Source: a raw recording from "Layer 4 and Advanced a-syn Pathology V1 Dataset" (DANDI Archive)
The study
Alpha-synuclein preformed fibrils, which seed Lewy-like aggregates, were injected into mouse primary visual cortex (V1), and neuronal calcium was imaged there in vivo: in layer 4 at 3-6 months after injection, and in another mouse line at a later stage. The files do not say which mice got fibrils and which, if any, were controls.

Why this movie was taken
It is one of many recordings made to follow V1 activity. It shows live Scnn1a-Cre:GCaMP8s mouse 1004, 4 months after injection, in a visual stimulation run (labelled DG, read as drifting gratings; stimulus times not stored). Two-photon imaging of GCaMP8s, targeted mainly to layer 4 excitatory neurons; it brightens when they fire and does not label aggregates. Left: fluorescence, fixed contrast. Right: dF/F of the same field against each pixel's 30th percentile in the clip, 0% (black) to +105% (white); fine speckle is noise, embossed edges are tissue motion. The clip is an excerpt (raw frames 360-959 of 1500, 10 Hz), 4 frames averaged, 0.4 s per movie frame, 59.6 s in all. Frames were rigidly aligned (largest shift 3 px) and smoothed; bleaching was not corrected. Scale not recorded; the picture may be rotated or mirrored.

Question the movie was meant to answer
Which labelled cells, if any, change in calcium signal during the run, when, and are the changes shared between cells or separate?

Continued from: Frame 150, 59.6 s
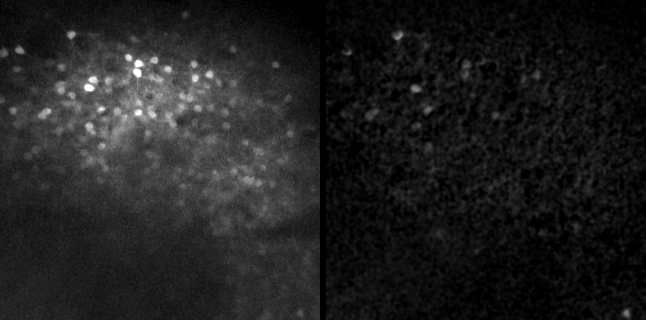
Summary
These are mainly layer 4 excitatory neurons, which receive thalamic input in V1. When they spike, calcium enters and GCaMP8s brightens; it dims as calcium is cleared. Over 59.6 s, scattered neurons burst against quieter spells. The clip opens in a shared rise whose cells faded by 1.6 s. An edge neuron stayed high from 2.4 s until it dimmed from 9.6 s, and one member of a close pair fired at 10.8 s. Broad neuropil rises of about 15-30%, with changing sets of somata, recurred irregularly, peaking near 2.4-4.0, 10.8, 14.8, 18.8, 23.6, 26.4, 30.4, 36.0-37.6, 41.2-41.6, 43.6, 47.2 and 56.8 s. The longest ran from 14.0 to about 20.8 s, with one brief dip. The upper-margin neuron fired strongly with its dendrites at 41.2 s and again at 47.2 s. A pair member fired at 56.8 s, then faded as a weak new rise began at 59.6 s. The brain moved during many of these surges, but some, such as 14.4 and 46.8-47.2 s, came in well-aligned tissue, and many somata stayed bright after the neuropil fell.

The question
Largely answered. Many individual neurons clearly change, and their timing is both separate and partly shared. Separate firing is clearest in the close pair: one member alone at 0.0 s, the other alone at 10.8-11.2, 38.8 and 57.6-58.0 s. Sharing is seen at 23.6-26.4 s, when a mid-field soma and a lower pair rise twice together, and at 41.6-46.8 s, when both close-pair members are active. At 30.4-31.2 s two flanking somata outlast the motion, confirming real signals; one of them fires again at 36.8 s without the other. Much of the neuropil rise is probably shared activity: it spans densely and sparsely labelled regions in proportion and correlates only weakly with residual displacement (r about 0.3). How much focus changes add remains uncertain. The movie cannot link any response to gratings or to pathology: stimulus times and treatment are missing.

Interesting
1. The close pair couples only sometimes. One member is active alone at 0.0 s, the other alone at 10.8, 38.8 and 56.8 s, and both at 41.6, 43.6 and 46.8 s. They may share some inputs but differ in tuning. The switching is clear; its cause is a guess. Signal cross-talk should be excluded with careful neuropil subtraction, then tuning curves and paired recordings compared.

2. Surges need neither large brain motion nor a grating run. Motion accompanies many surges here, which could reflect running or arousal. But a steadier grating run of this mouse also shows neuropil rises of up to about 20%, unrelated to displacement, and a spontaneous run a month earlier shows rises of up to about 40%. Widely coherent neuropil activity independent of the stimulus is known from layer 2/3 of mouse V1 (PMC5519560). I am fairly confident that real shared activity is involved, not of its source. Pupil and running records, stimulus times and a calcium-insensitive second fluorophore would separate the causes.

3. Some somata stay high for seconds (edge neuron, 2.4 to about 10 s; upper-margin neuron, 47.2-49.2 s), while dendrite-like processes fade sooner. The indicator itself can fall by half in about 0.2 s (fly visual neurons, PMC10060165), as the rapid neuropil drops suggest, so this points to sustained firing or slow somatic clearance, perhaps from heavy calcium load. I am moderately sure of the persistence, less of the dendritic difference, given focus. Faster volumetric imaging with cell-attached recording would test both.

